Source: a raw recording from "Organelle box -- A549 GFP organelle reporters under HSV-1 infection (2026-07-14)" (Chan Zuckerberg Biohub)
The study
Live A549 human lung adenocarcinoma cells, each well carrying one GFP-tagged organelle marker, are left uninfected or given mCherry-tagged herpes simplex virus 1 (HSV-1) at MOI 3, then imaged on a spinning-disk confocal every 3 h. For this marker there are 32 infected fields (wells C1, D1) and 16 uninfected fields (A1, B1).

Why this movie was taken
It is one field of a systematic collection pairing organelle reporters with infection; nobody chose it for what it shows. Virus was added at 0 h; the 7 frames are at 0, 3, 6, 9, 12, 15 and 18 h. Top left: GFP-NCLN, an endoplasmic reticulum marker (maximum projection, which may not span the whole cell depth). Top right: label-free phase, one plane. Bottom left: viral mCherry, which fills infected cells, one plane. Bottom right: Hoechst (DNA), one plane. Scale 0.351 µm per pixel. Fluorescence is shown at gamma 0.7 with fixed contrast, and the brightest parts can saturate. Bleaching, drift and focus are not corrected. Cells can move, divide or detach unseen between frames.

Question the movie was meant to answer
Do the ER marker, cell shape, DNA stain and viral mCherry signal change over 18 h after virus is added, and if so when and in which cells?

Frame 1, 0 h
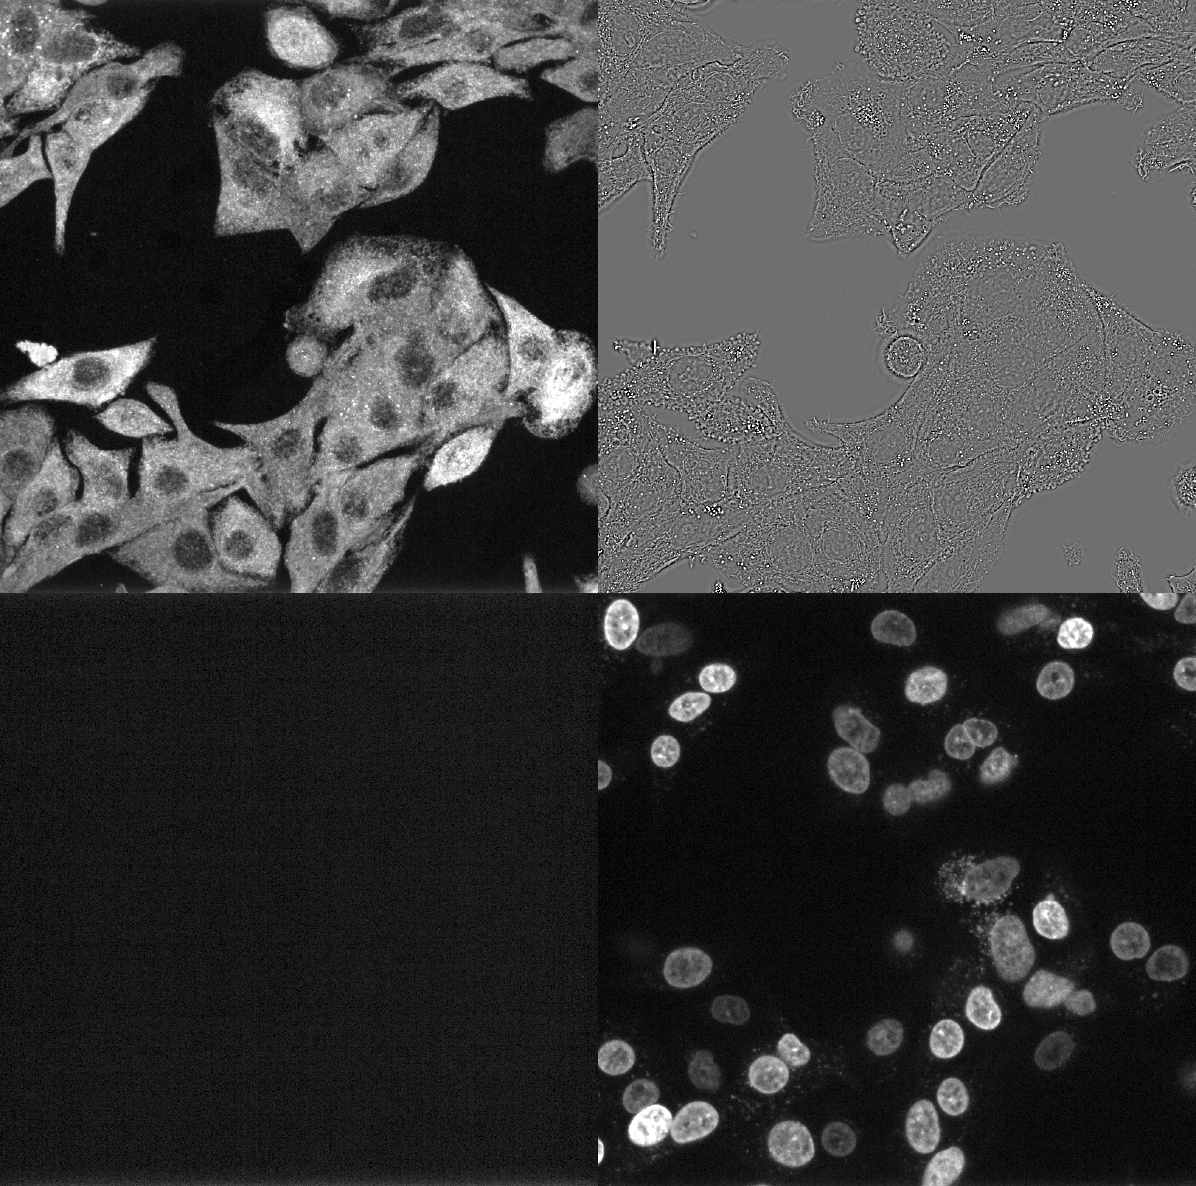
These are A549 lung epithelial cells growing as spread islands with open gaps between them, and they are still in their pre-infection state. GFP-NCLN labels nicalin, an ER membrane protein that, from other work, belongs to a complex beside the Sec61 translocon that helps insert multi-span membrane proteins. Here the ER fills each cytoplasm as a fine, nearly continuous mesh with scattered bright puncta and leaves the nuclei dark. Narrow or compact cells look brighter than flat ones, probably because more ER is stacked in the projection, though reporter expression may also differ.

HSV-1 is known to deliver its genome through nuclear pores, transcribe and replicate it in the nucleus, make its glycoproteins on the ER, and send capsids out across the nuclear envelope, which is continuous with the ER. The experiment therefore asks whether viral takeover reshapes both compartments.

No cell has mCherry above background, as expected before viral genes have been expressed; incoming particles would probably be too faint to see. Most nuclei are smooth ovals with textured chromatin and dark nucleolar gaps. Fine Hoechst specks surround the nuclei of a few large, flat cells, possibly dye in lysosomes or cytoplasmic DNA. One cell at an island edge is already round, so rounding alone will not prove infection.

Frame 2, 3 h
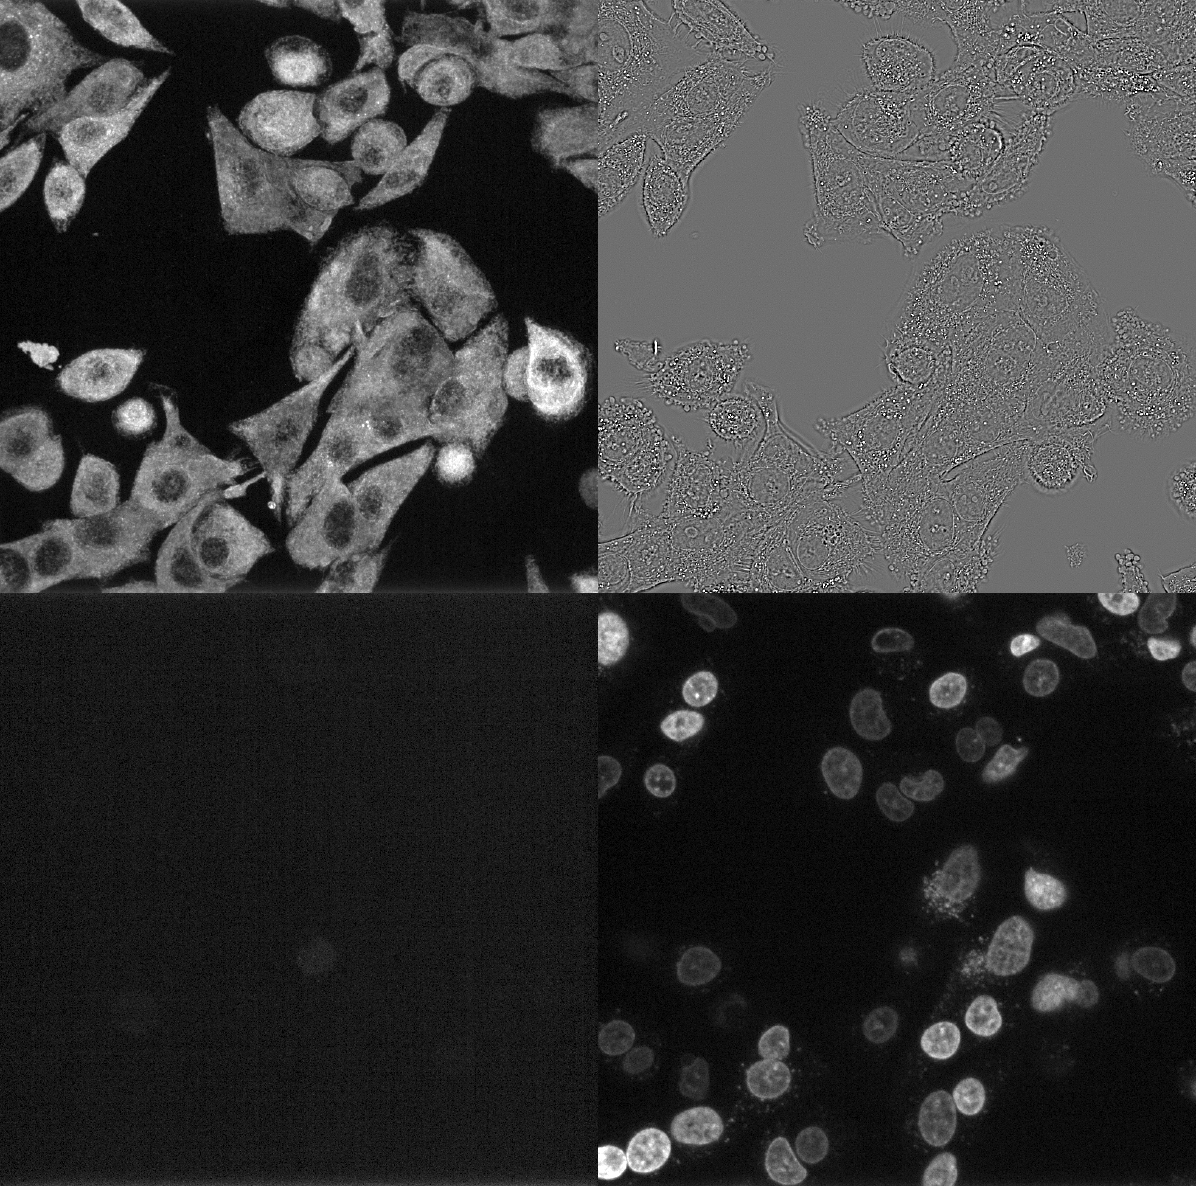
Many cells are pulling in their edges and loosening from their neighbours. Gaps have opened within the lower island, thin strands still bridge some of them, and several flat cells of the upper island are now compact domes. Two spindle-shaped cells, one beside each arm of the lower island, have become balls. The area covered by ER has shrunk by about a tenth, whereas islands in three uninfected fields stay spread at this time. This implies actomyosin contraction with loss of adhesion that follows virus addition, through early infection, which HSV-1 is known to cause, or through something else in the inoculum.

Viral mCherry is only just detectable: in the cell that was already round at 0 h, more faintly in both newly rounded spindle cells, and barely in the isolated upper cell. The first was just as round at 0 h without signal, so thickness alone does not explain it and early viral expression is likely. Most contracted cells show none, so rounding does not yet track with the reporter.

The ER is still a fine mesh around dark nuclei; its brightness in rounded cells probably reflects stacking. Most nuclei remain smooth ovals, some dimmer and more evenly stained. The isolated upper cell's nucleus already has a Hoechst rim around a dimmer interior, possibly the first chromatin displacement, though a shifted focal plane could mimic it.

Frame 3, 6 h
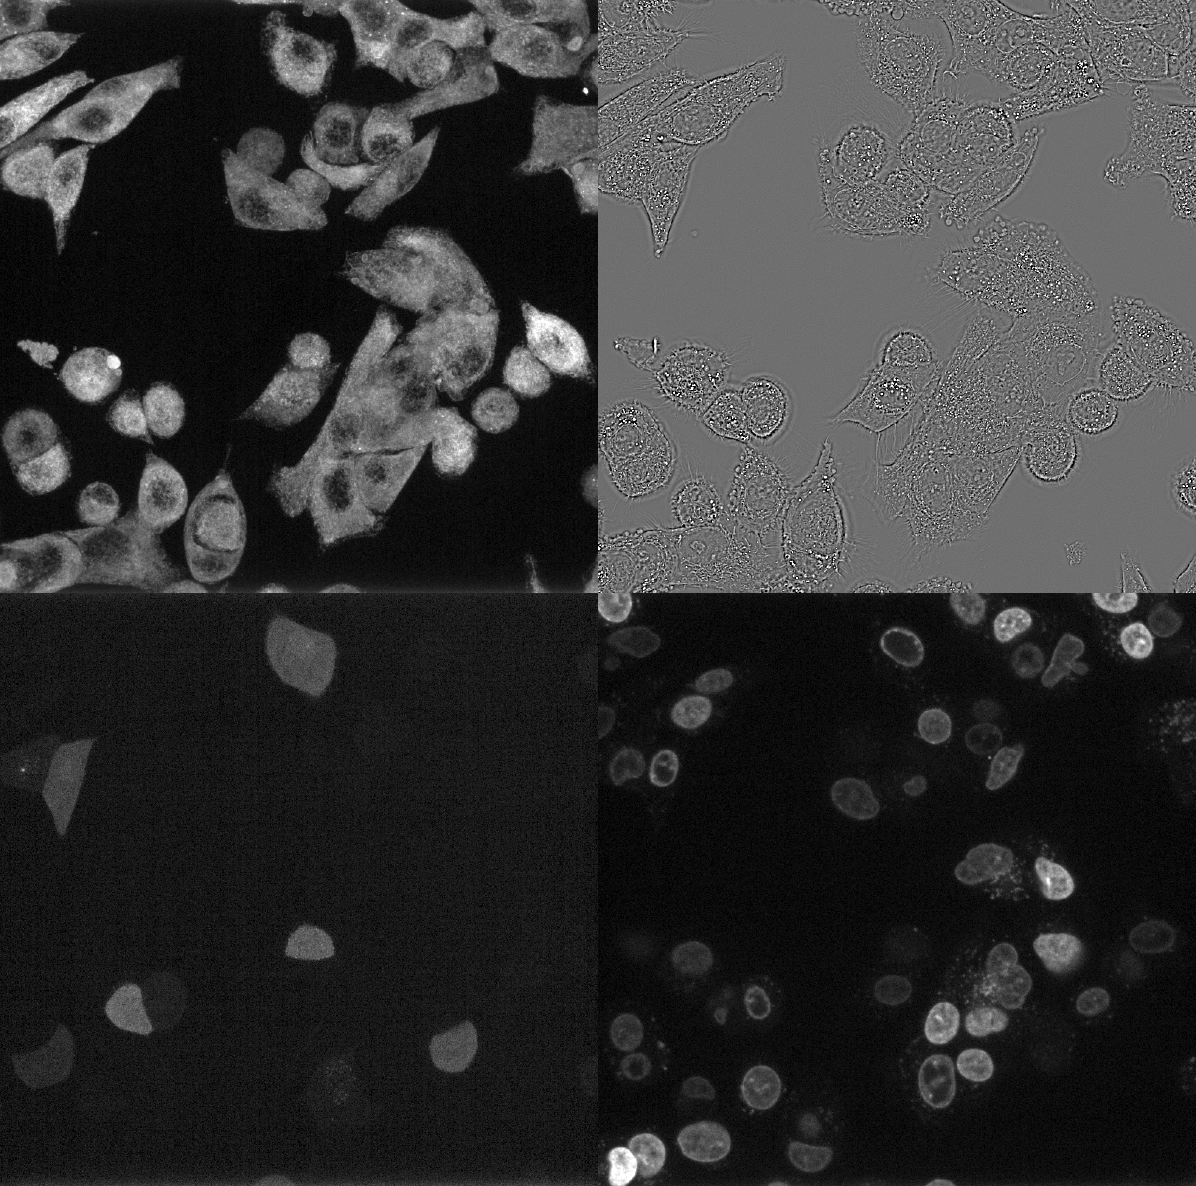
Viral gene expression has now clearly started, but out of step between cells. About six cells hold mCherry throughout, a few are barely above background, and most have none. At MOI 3 nearly every cell could receive virus, so the spread probably reflects genome dose, entry timing or cell state; in other HSV-1 work onset varied by more than 3 h between cells under a common protocol (PMC5671993). The island-edge ball and both rounded spindle cells that were faint at 3 h are now among the bright ones, so those hints were early viral expression.

The isolated upper cell, a spindle cell on the left and a weakly positive ball have nuclei with a Hoechst rim around a dim interior. This fits host chromatin being pushed outward by growing replication compartments, a known effect. The first mCherry foci have also appeared, and in weak cells: the left spindle cell's neighbour has one bright focus among faint specks, and a barely positive lower-island cell has many fine specks over its rimmed nucleus. These may be replication or assembly sites that concentrate the reporter early.

The isolated and left spindle cells remain spread, while several balls lack mCherry, so rounding still does not track with the reporter. The lower island keeps retracting and shedding cells. The ER mesh persists, with no change specific to positive cells. One mCherry-negative cell appears to enclose another, its nucleus pressed into a crescent, possibly entosis.

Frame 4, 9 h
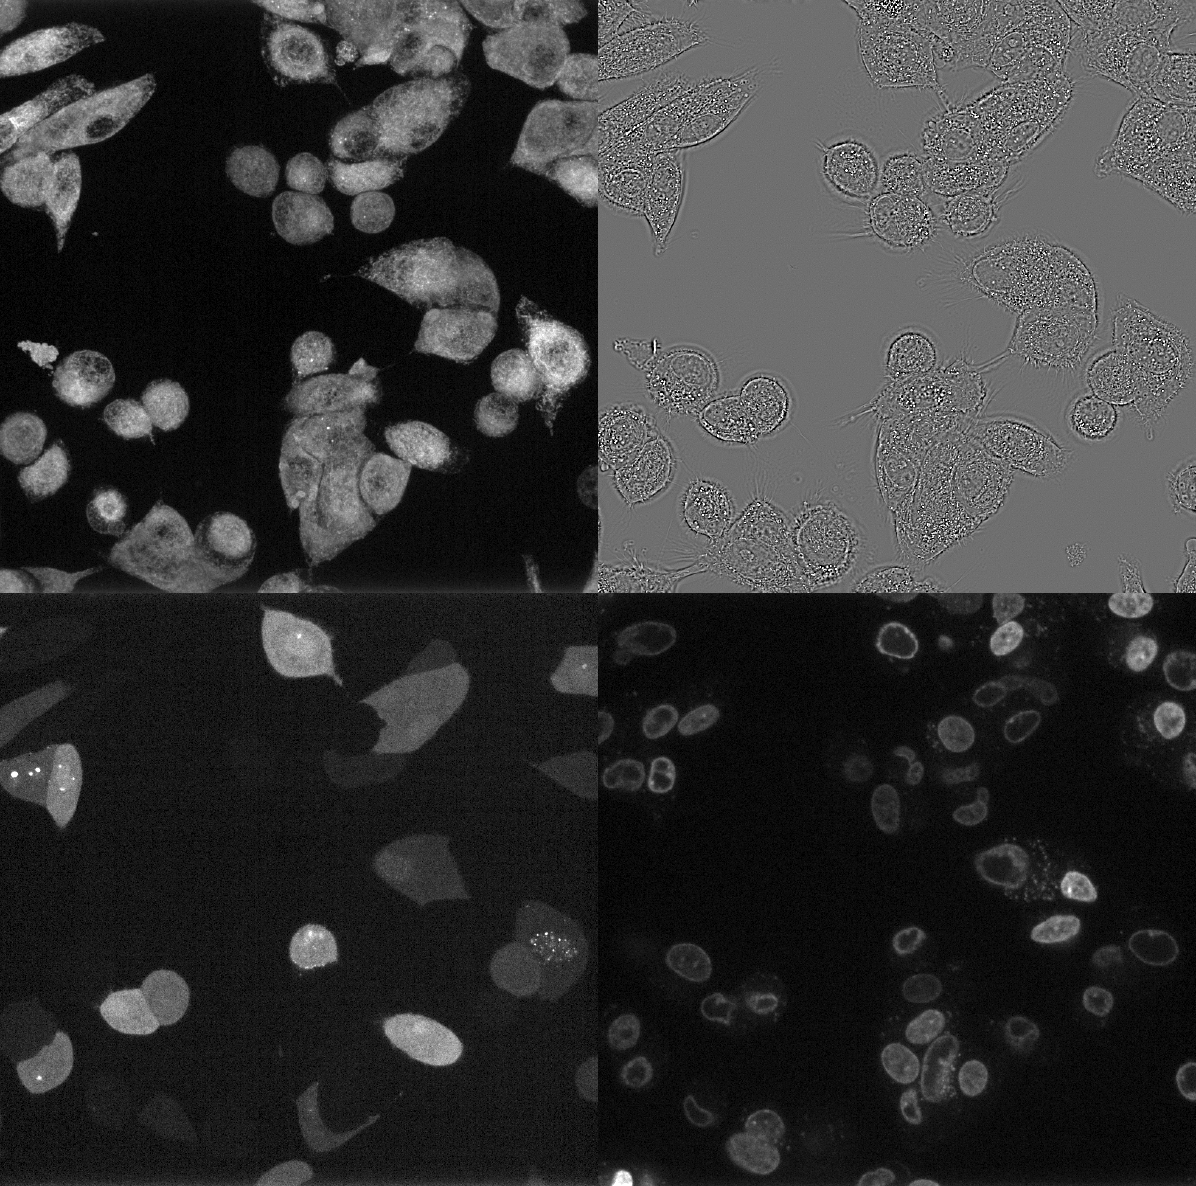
Viral gene expression is now spreading through the population and intensifying within cells. About twenty-five of some forty-six cells in view hold mCherry, from faint to bright, against about seven at 6 h. One barely positive ball beside a bright partner is now strong, so at least some weak cells were late rather than resistant.

Nuclear mCherry foci are spreading too. The left spindle cell's neighbour now has three bright ones in place of one, and the isolated upper cell, the left spindle cell and the large right-hand cell have gained their first, the last as a field of fine specks. These may be sites of viral replication or assembly that concentrate the reporter, or aggregates. More nuclei have a Hoechst rim around a dim interior, consistent with expanding replication compartments.

The ER of two positive cells, the isolated one and a large spread one at the right, is brighter around the nucleus, possibly through ER crowding there as the edges withdraw. A ball with little mCherry has a similar ring, so this is not infection-specific.

The lower island has split, leaving a thin strand. Mostly negative cells have rounded in the upper cluster, while one bright ball has elongated again, so rounding is partly reversible.

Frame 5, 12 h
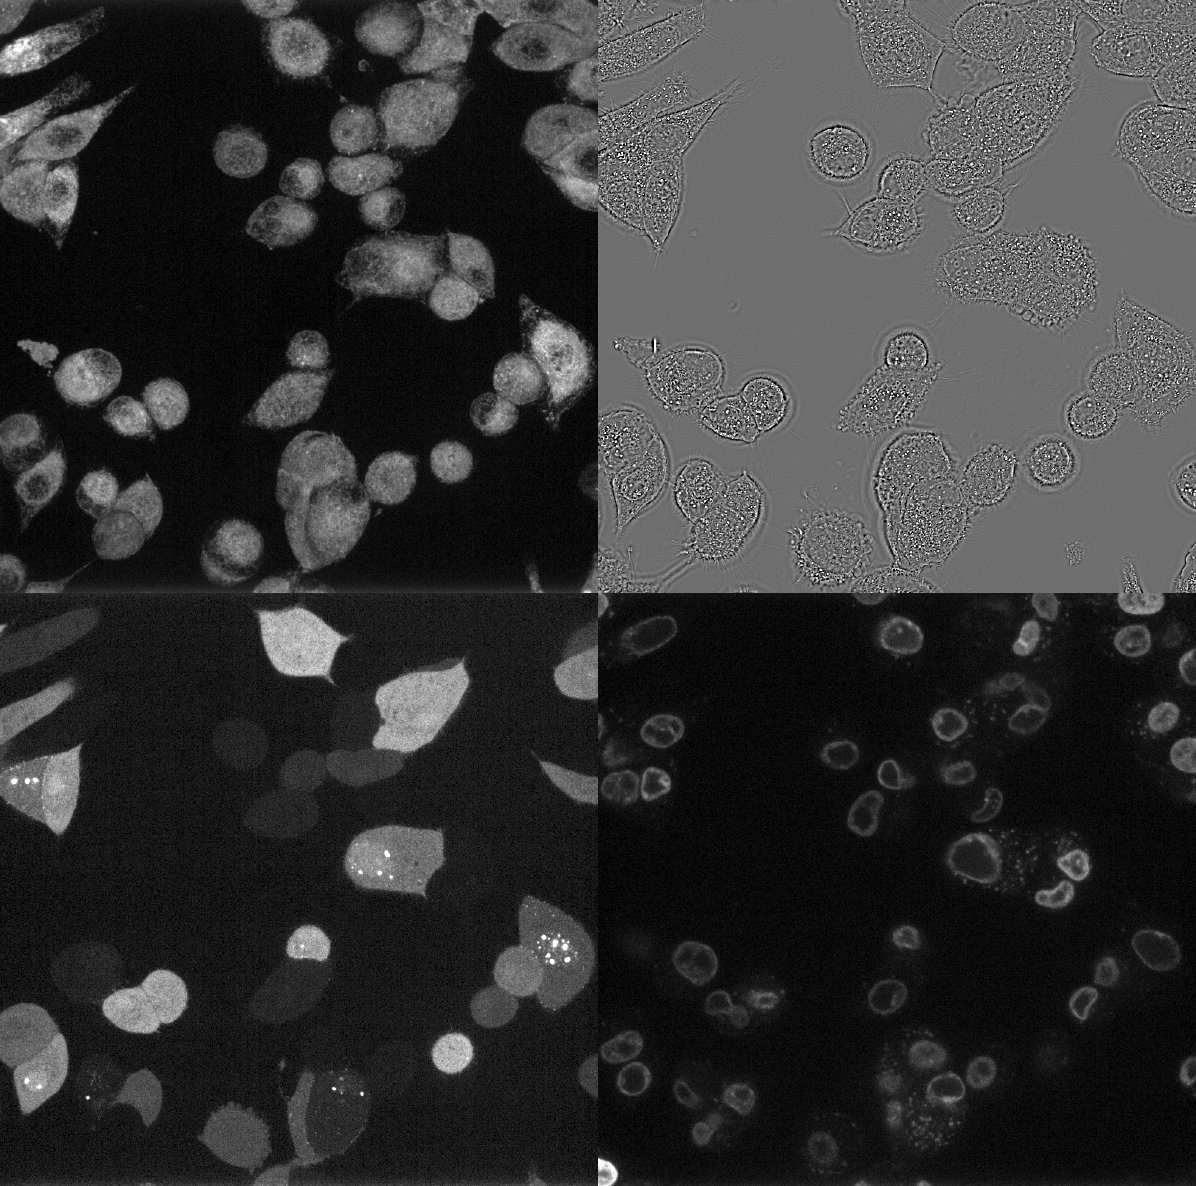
Viral expression is now reaching most of the population. About thirty-four of some forty-five cells hold mCherry, and several upper-cluster balls that lacked it are faintly positive. The upper cell beside them has brightened strongly, so uneven onset looks increasingly like delay rather than resistance.

Nuclear mCherry foci are maturing: about half a dozen larger bodies now stand among the large right-hand cell's fine specks, and the central cell's faint specks have given way to bright foci over its rimmed nucleus. Growth and fusion probably account for this, as ICP4-labelled replication compartments coalesce while chromatin moves outward in other cells (PMC6832731). New foci also lie over a rimmed nucleus in a lower-island cell. The isolated upper cell and left spindle cell have lost theirs while staying bright, so foci may disperse or simply leave the single plane.

The two cells at the top of the lower island have separated from it and many cells are more compact, while the bright cell that elongated by 9 h is round again. ER lies to one side in several balls, some barely positive, which suggests crowding during rounding rather than a virus-specific change.

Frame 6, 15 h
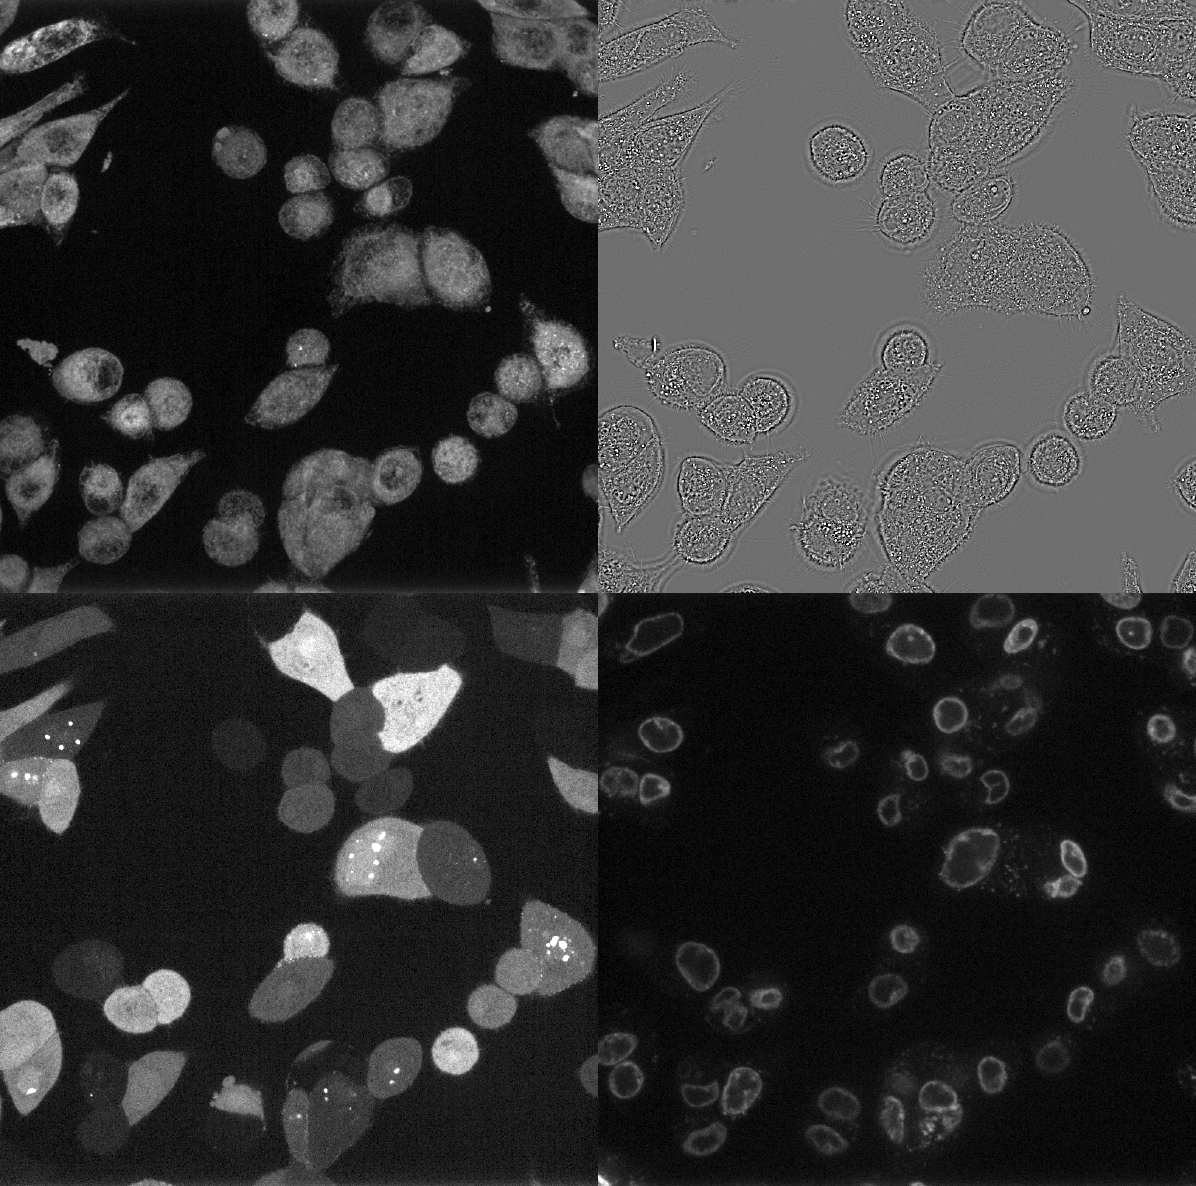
Viral expression is now reaching nearly every cell, including late starters. The elongated cell below a bright ball, the lower island's right-hand cell and the central cell's neighbour were faint or close to background at 12 h and are now clearly mCherry-positive. A few cells remain barely positive, so delay explains most of the unevenness, though resistance may explain the rest.

Foci can form early: a left-hand cell that was nearly dark now has four compact bodies despite modest overall signal. Focus formation thus seems not to depend simply on total reporter level. Small puncta line the bright ball's contact with the elongated cell, possibly virus particles sent to the junction, a known HSV-1 route.

The central cell's neighbour and the adjacent ball, each with its own nucleus at 12 h, now look like one smooth oval with two nuclei and similar mCherry throughout, from fusion, engulfment or overlap. Sharp mCherry steps between other touching cells argue against widespread fusion. The cell pair that looked entotic now lies as two partly overlapping cells: one is bright and blebbing, the other barely positive, and both nuclei are rimmed. If one cell was truly inside the other, it has come out. The ER remains a mesh, with no consistent change tied to infection.

